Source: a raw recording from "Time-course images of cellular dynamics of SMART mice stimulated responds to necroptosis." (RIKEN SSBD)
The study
Primary peritoneal macrophages and embryonic fibroblasts from transgenic mice expressing SMART were filmed in culture, untreated or given cell-death stimuli, some with a RIPK3 inhibitor or lacking Ripk3 or Mlkl. SMART is an ECFP/Ypet FRET sensor built on an MLKL fragment; its FRET/CFP ratio rises with RIPK3-MLKL activation, a step in necroptosis. The collection allows sensor signal and cell behaviour to be compared across these conditions.

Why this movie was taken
It is an untreated wild-type macrophage recording, with no stimulus given, for comparison with the treated cells. Left, grey: summed CFP + FRET fluorescence. Right, same cells: hue is the FRET/CFP ratio relative to the median of bright pixels in the first two frames (blue 0.8 or less, cyan 0.95, green 1.1, yellow 1.25, red 1.4 or more); brightness follows the left panel, and pixels too dim for a ratio are grey. Widefield, 60x oil, 37 C; 30 frames, 5 min apart, covering 90 to 235 min of a longer recording. Small crop, enlarged 2x to 0.107 µm/pixel. Background subtracted and lightly smoothed; bleaching not corrected. Hue is unreliable in dim areas and at moving edges.

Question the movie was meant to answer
Without a stimulus, how do the FRET/CFP ratio and the shape of the cells behave over time?

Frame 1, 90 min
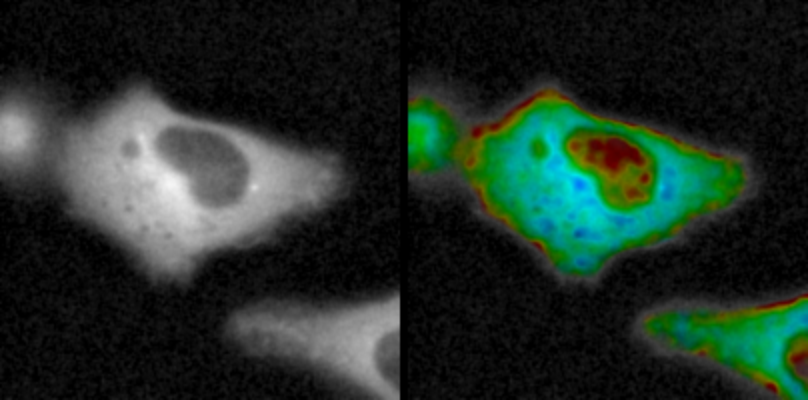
These are peritoneal macrophages, wild type and unstimulated, carrying SMART, a FRET sensor built on a fragment of MLKL. In necroptosis, as known from other work, RIPK3 phosphorylates MLKL, which oligomerizes and moves to the plasma membrane, permeabilizing it so that the cell swells and ruptures. SMART's FRET/CFP ratio rises with that activation. With no death signal, RIPK3 should stay largely idle, so this recording tests how steady the ratio is in living cells that still move and change shape.

At 90 min the central macrophage looks intact and adherent: it is spread into a broad polygon with a tapering, slightly ruffled process, and it retains its soluble sensor, as a ruptured cell would not. The sensor fills the cytoplasm but is scarcer in the bean-shaped nucleus, and small round gaps are probably vacuoles or endocytic compartments, common in macrophages. The thick cytoplasm has a ratio around or below the reference median, giving no sign of widespread RIPK3-MLKL activation. The high values in the nucleus and along the margins lie where sensor is dim or the cell thin, so they are poor evidence for activation. A neighbour extending a process shows the same pattern; the rounder cell beside it is too blurred and cropped to judge.

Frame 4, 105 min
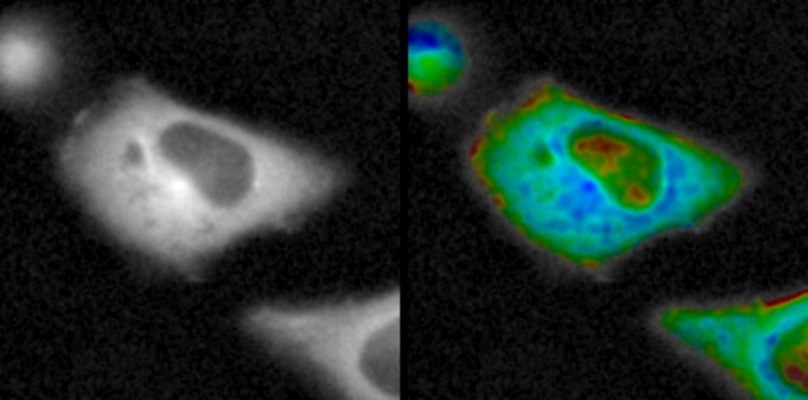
The unstimulated macrophage keeps remodelling its edge while showing no sign of MLKL activation. At 95 min it pushes out small, blunt ruffles at two opposite corners; these subside within minutes, and by 105 min the side facing the round cell has become a broad, curved margin with a small ruffle. Such quick turnover probably reflects local actin assembly and collapse; unstimulated macrophages are known to ruffle constitutively (PMC4823870). The cell neither balloons nor loses its soluble sensor, and its largest vacuole-like gap, about 2 µm wide, persists and becomes more oval.

Its FRET/CFP ratio falls slightly in cytoplasm and nucleus, opposite to the rise expected from RIPK3-MLKL activation; uncorrected YPet bleaching could contribute. The neighbour draws its process tip back by about 1.5 µm as its nucleus moves toward it, so that process is not extending now. The round cell shifts back and forth, probably weakly attached; its opposing high and low ratio halves reverse between frames, suggesting movement between exposures rather than signalling.

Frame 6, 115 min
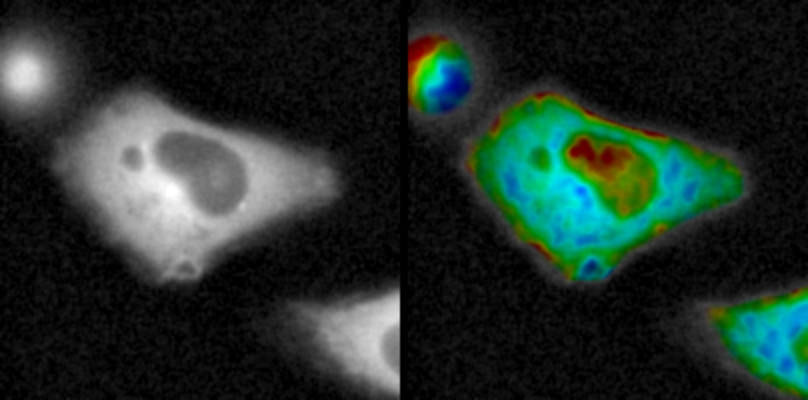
The unstimulated macrophage has formed what is probably a macropinocytic cup: at 115 min a sensor-bearing rim encloses a dark lumen about 2 µm wide at the corner facing its neighbour, where only a faint ruffle lay at 110 min. In macrophages, actin-driven ruffles can fold back and engulf fluid, but whether this one seals or collapses is not yet visible. The opposite corner briefly sharpens into a point and then rounds off, while the tapered process becomes blunt and ruffled. The earlier vacuole keeps its width of about 2 µm.

Cytoplasmic SMART ratio edges back up, still around or below the reference median. This partial recovery argues against bleaching alone for the earlier dip, and the neighbour does not share it. The higher nuclear ratio is patchy, changes between frames and comes from dim sensor; the cup's low ratio is unreliable at a moving edge. Neither indicates MLKL activation.

The neighbour re-extends its tip by about 1 µm at 110 min, then by 115 min withdraws its process by 5–7 µm as its nucleus shifts away, leaving a faint, blurred tip while its cytoplasm brightens: probably contractile retraction that thickens the cell.

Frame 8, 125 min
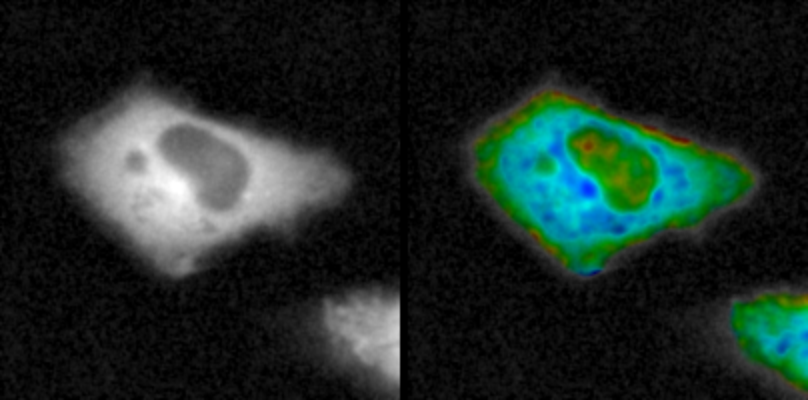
The unstimulated macrophage keeps cycling its edge ruffles without losing its spread shape. The presumed macropinocytic cup is gone by 120 min, leaving a sharp corner. No comparably sized new vacuole lies just inside, so the cup may have collapsed, although sealing followed by rapid shrinkage could be missed at 5 min intervals. At 120 min small ruffles rise at the opposite corner, the side nearest the round cell and the process tip. By 125 min they have largely subsided, while the corner that bore the cup blunts around a new small, folded ruffle and a low bulge appears along the process flank, consistent with local actin turnover. The older vacuole persists at about 2 µm.

SMART's cytoplasmic ratio slips down again, and the patchy high nuclear ratio falls too, further weakening any reading of that patch as MLKL activation. The sensor is still retained.

The neighbour sprouts short, spiky projections at 120 min, then pulls back into a blunt, ruffled front by 125 min, continuing its retraction. The round cell leaves the field, so its fate is unknown.

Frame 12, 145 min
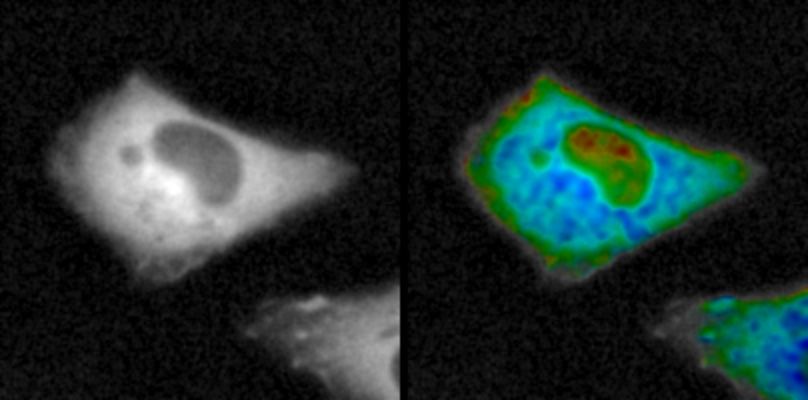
The unstimulated macrophages keep remodelling, and the neighbour now reverses its retraction. Its front shows ridge-like ruffles at 130–135 min and becomes smooth and blurred at 140 min, perhaps lifted out of focus. By 145 min it has advanced roughly 6 µm as a thin, ruffled protrusion with small spikes. Such a fast return probably reflects renewed actin-driven protrusion, though a raised front settling back into focus could add to it.

The central macrophage loses its flank bulge by 130 min. One corner broadens into a ruffle at 135 min, then sharpens to a point. The corner that bore the cup stays smooth until a thin lamella with looped ridges appears there at 145 min, so this corner ruffles repeatedly and may be a preferred site of actin assembly. The old vacuole keeps its size, as a settled compartment would.

Cytoplasmic SMART ratio fluctuates below the reference median in both cells. The dim nucleus reads highest at 140 min and then eases, with no matching cytoplasmic rise, swelling or sensor loss, so MLKL activation remains unsupported.

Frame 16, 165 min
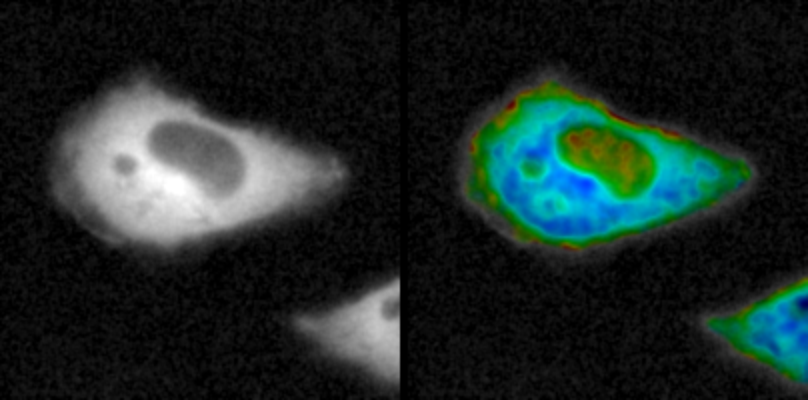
The neighbouring macrophage abandons its advance. By 150 min its broad, ruffled front has collapsed to a taper trailing one faint thread, probably a retraction fibre still stuck to the substrate. The thread is gone by 155 min, the tip is smooth and blunt by 160 min, and it then sharpens again, about 5 µm behind its 145 min position. The burst of protrusion was therefore short-lived, as expected if new adhesions failed to hold against contractile pull.

The central macrophage loses the ridges of its corner lamella by 150 min, leaving only a dim, thin skirt there. It raises small ruffles along that side at 155–160 min, and by 165 min its thicker body has drawn into a teardrop while a thin, ruffle-edged lamella still fringes the broad end. Its nucleus turns from bean-shaped to more oval, probably following the change in cell shape. This rounding comes without ballooning or sensor loss, and the old vacuole persists.

Cytoplasmic SMART ratio stays below the reference median in both cells. The dim nuclear ratio dips and recovers without a cytoplasmic rise, so shape changes here proceed without detectable MLKL activation.

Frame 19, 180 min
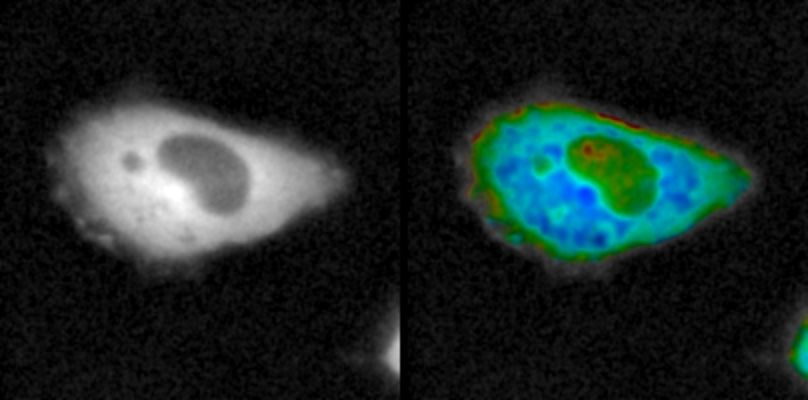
The neighbouring macrophage resumes its retraction, in a quick pull rather than a steady slide. Its tip moves only about 1 µm by 170 min, then withdraws roughly 5 µm by 175 min and about 3 µm more by 180 min, leaving a faint trailing wisp and almost exiting the field. This timing would fit adhesions holding against contractile tension and then releasing, though adhesions are not labelled here.

The central macrophage fans its process tip into a ruffle at 170 min, smooths it by 175 min and tapers it again by 180 min. It loses its sharp corner while small knobs and ruffles appear along the broad end; brief blebbing is possible, but the cell neither balloons nor loses sensor. Its nucleus is bean-shaped again, so the earlier oval form was temporary, and the old vacuole persists.

The process's SMART ratio is about 1% higher at 170–175 min, when its sensor is dimmer, then falls back as the process brightens. Since the ratio here varies inversely with brightness, process thickness is a likelier cause than signalling. The bulk cytoplasm stays below the reference median and the dim nucleus eases by 180 min, so there is still no sustained sign of MLKL activation.

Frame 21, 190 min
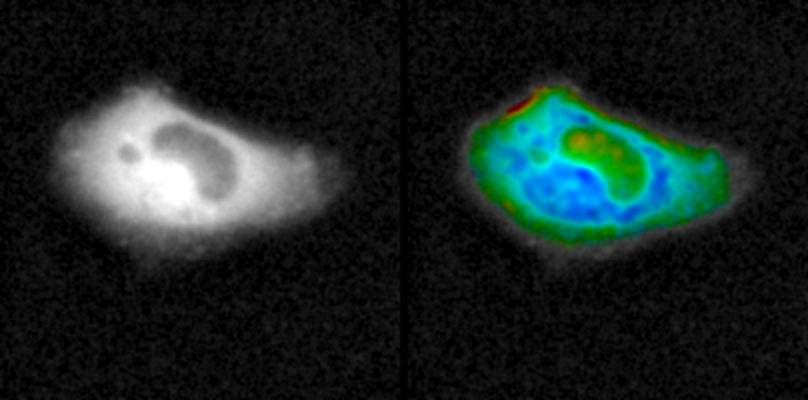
The central macrophage redistributes its cytoplasm as it keeps remodelling its edge. By 185 min it draws out a pointed corner 2–3 µm beyond its earlier margin, with nearly straight edges between corners, as if tension were pulling between a few anchored points. The sensor-rich part of its process pulls back about 3 µm, leaving a faint, thin fringe in front. By 190 min the corner has blunted, the process has widened and recovered about 1 µm with a ruffled front, and a dim skirt spreads along one flank. Sensor brightens in the hollow of the nucleus, which becomes narrower and more curved. Soluble sensor reports thickness in widefield, so cytoplasm has probably piled up there, though blur suggests a focus shift also contributes.

SMART's ratio stays low in this thick cytoplasm. The process reads low at 185 min when bright and contracted, and rises at 190 min as it spreads and dims, so the rise probably follows thickness. With the old vacuole and sensor retained, MLKL activation remains unsupported. The neighbour withdraws by 185 min, leaving a small remnant on the substrate that dims sharply but is still just detectable at 190 min.

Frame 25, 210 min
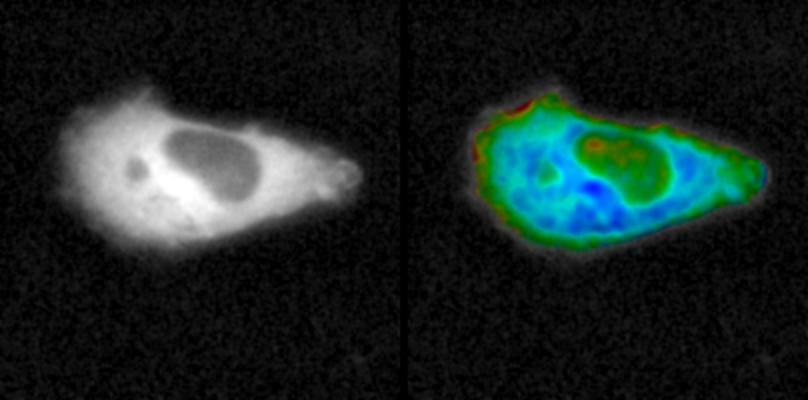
The macrophage spreads its piled-up cytoplasm out again, then makes another brief, multi-cornered stretch. By 195 min the bright mass in the nuclear hollow shrinks to a strip, while the nucleus broadens and its hollow becomes shallower, so the narrow form at 190 min was reversible. Re-flattening of the cell probably contributes, along with sharper focus. By 200 min the broad end is pulled into pointed corners with nearly straight or concave edges between them, again suggesting tension between anchored points, and nucleus and vacuole are both carried about 1.5 µm toward the process. By 205 min the corners largely withdraw and the nucleus slides back about 2 µm, leaving a rounded end and a smooth, tapered process. At 210 min the process tip carries a small, ring-like ruffle, possibly a new macropinocytic cup.

SMART's ratio in the process drops back by 195 min as the process brightens, confirming that its rise was transient, and the bulk cytoplasm stays low. The dim nuclear ratio eases after 200 min. With sensor and old vacuole retained and no ballooning, these shape changes still proceed without detectable MLKL activation.

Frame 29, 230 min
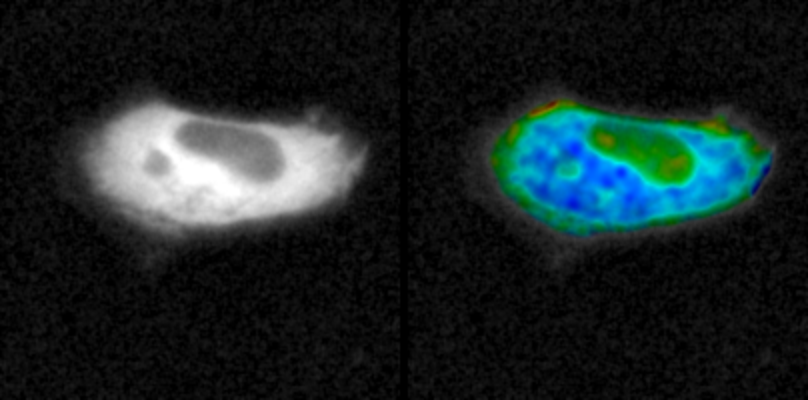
The macrophage pulls its broad end toward its process, possibly the start of a small net displacement. By 215 min the ring-like ruffle at the tip is gone and no comparable vacuole lies behind it, so that presumed cup probably collapsed. The process broadens by 220 min as small knobs rise around the opposite end, then sharpens to a point at 225 min. The larger change comes by 230 min: the broad end withdraws about 2 µm, the nucleus moves about 3 µm and the vacuole about 1.5 µm the same way, and the tip, now a wide front with spiky ruffles, advances only about 1 µm. The neighbour's remnant on the substrate stays put, so this is cell movement and not stage drift. The pattern fits contraction at the rear with protrusion ahead. Faint, thin tails at the withdrawn corners suggest parts of the edge stay attached. The cell narrows, its nucleus elongates and cytoplasm brightens beside it, again suggesting local thickening.

SMART's cytoplasmic ratio rises slightly at 215 min, then falls to among its lowest values by 230 min as the cytoplasm brightens; the nuclear rise at 215–220 min also eases. Sensor is retained, so this contraction does not resemble necroptotic swelling.

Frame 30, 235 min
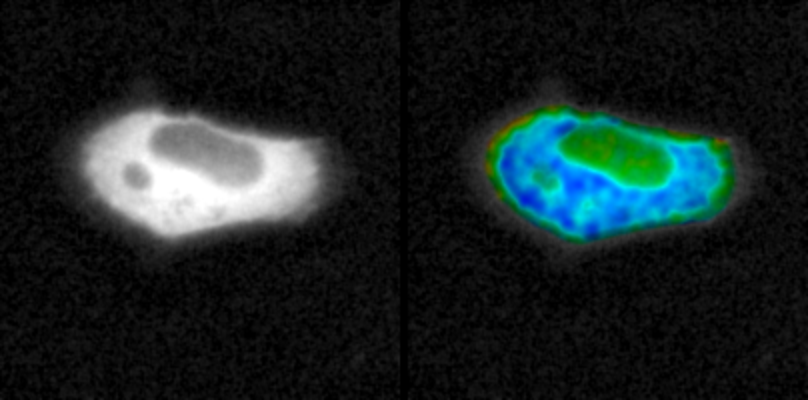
The macrophage abandons its possible forward shift by pulling in its process. The ruffled front loses its spikes and withdraws about 4 µm into a blunt end with a faint, thin fringe, while the nucleus moves back about 3 µm and the vacuole about 2 µm toward the broad end. That end's margin barely moves and the neighbour's substrate remnant stays in place, so stage drift does not explain the change; contraction of the process, pushing cell contents rearward, probably does. The 230 min shift was therefore not sustained migration. The cell is now shorter and more compact, its outline about 9% smaller than 5 min earlier, with bright cytoplasm beside the nucleus, consistent with thickening. One flank draws into a corner, and faint tails still mark two withdrawn corners.

SMART's ratio stays low in the thick cytoplasm, and the dim nucleus becomes more even as its higher patches fade. Over 145 min this unstimulated cell repeatedly changes shape while its ratio fluctuates without a sustained rise. It keeps its soluble sensor and never balloons, so detectable RIPK3-MLKL activation remains unsupported; slight activation masked by uncorrected bleaching cannot be excluded.

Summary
SMART is a FRET sensor built on an MLKL fragment. In necroptosis, as known from other work, RIPK3 activates MLKL, which oligomerizes and permeabilizes the plasma membrane; SMART's ratio rises with that step (PMC6203740). In this unstimulated macrophage the pathway shows no detectable activation while the cell edge keeps remodelling. Ruffles, probably actin-driven, appear and subside within about 5–10 min, several times at the same corner (95, 115, 125, 145 min). Cup-like ruffles form at 115 and 210 min and vanish by the next frame, probably without lasting uptake. The cell is a broad polygon at 90 min, a teardrop at 165 min and many-cornered at 200 min. At 230 min its rear pulls in as its front ruffles, but by 235 min the process retracts and the cell is compact, having barely migrated. The neighbour withdraws to 125 min, re-advances by 145 min, then retracts out of view by 190 min, partly in abrupt pulls, leaving a faint remnant on the substrate. Cytoplasmic SMART ratio falls about 5% by 130 min, then hovers until a second small dip as the cell compacts, and the central cell retains its soluble sensor throughout.

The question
Without a stimulus, the FRET/CFP ratio does not rise in a sustained way. Cytoplasm reads about 0.98 of the reference at 90 min, 0.92 at 130 min, 0.92–0.95 from 135 to 225 min (apart from about 0.91 at 185 min), and 0.90 at 230–235 min. Small rises, as in the process at 190 min, reverse and come when that region is dimmer. Shape changes continually and the cell ends smaller in outline, without ballooning; its summed sensor signal even rises by roughly 15–20%. By contrast, the central cell in the treated wild-type recording of this set rises from about 0.93 to 1.18 in some 45 min, then falls and loses most of its sensor. In the treated Ripk3-/- recording the ratio drifts down from about 1.01 to 0.89, so a slow fall needs no RIPK3. The movie answers clearly for this one cell over 145 min, but only partly in general: the neighbour leaves, the round cell is unreadable, and uncorrected bleaching could hide slight activation. Nuclear and marginal ratios are unreliable.

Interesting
1. The cell's footprint shrinks by about a fifth, from roughly 380 to 300 µm², mostly in the last 10 min, while its cytoplasm brightens by about half. Contraction probably thickens the cell, but thickening alone should conserve total sensor, so synthesis, focus or light collection may add. The lower ratio could reflect YPet bleaching, thickness or background effects, or real sensor change. Shrinkage is fairly certain, its cause is not. Confocal volume imaging, bleaching controls and a non-responsive sensor would separate these.

2. A round gap, probably a vacuole about 2–2.5 µm wide, persists for 145 min although the cup-like ruffles are brief. It may be a stable endocytic or phagocytic compartment rather than a fresh macropinosome. Persistence is clear, identity uncertain. Fluid-phase dextran, LAMP1 and pH-sensitive dyes would test it.

3. Both macrophages protrude and retract with little sustained advance; the neighbour pulls back abruptly at 170–180 min, and the central cell's contents slide 1.5–3 µm toward the process at 200 and 230 min and return within 5 min. Faint tails remain at its withdrawn corners. Adhesions may hold, then release under myosin tension; confidence is moderate. Filming labelled paxillin and actin faster, with and without a myosin inhibitor, would test this.

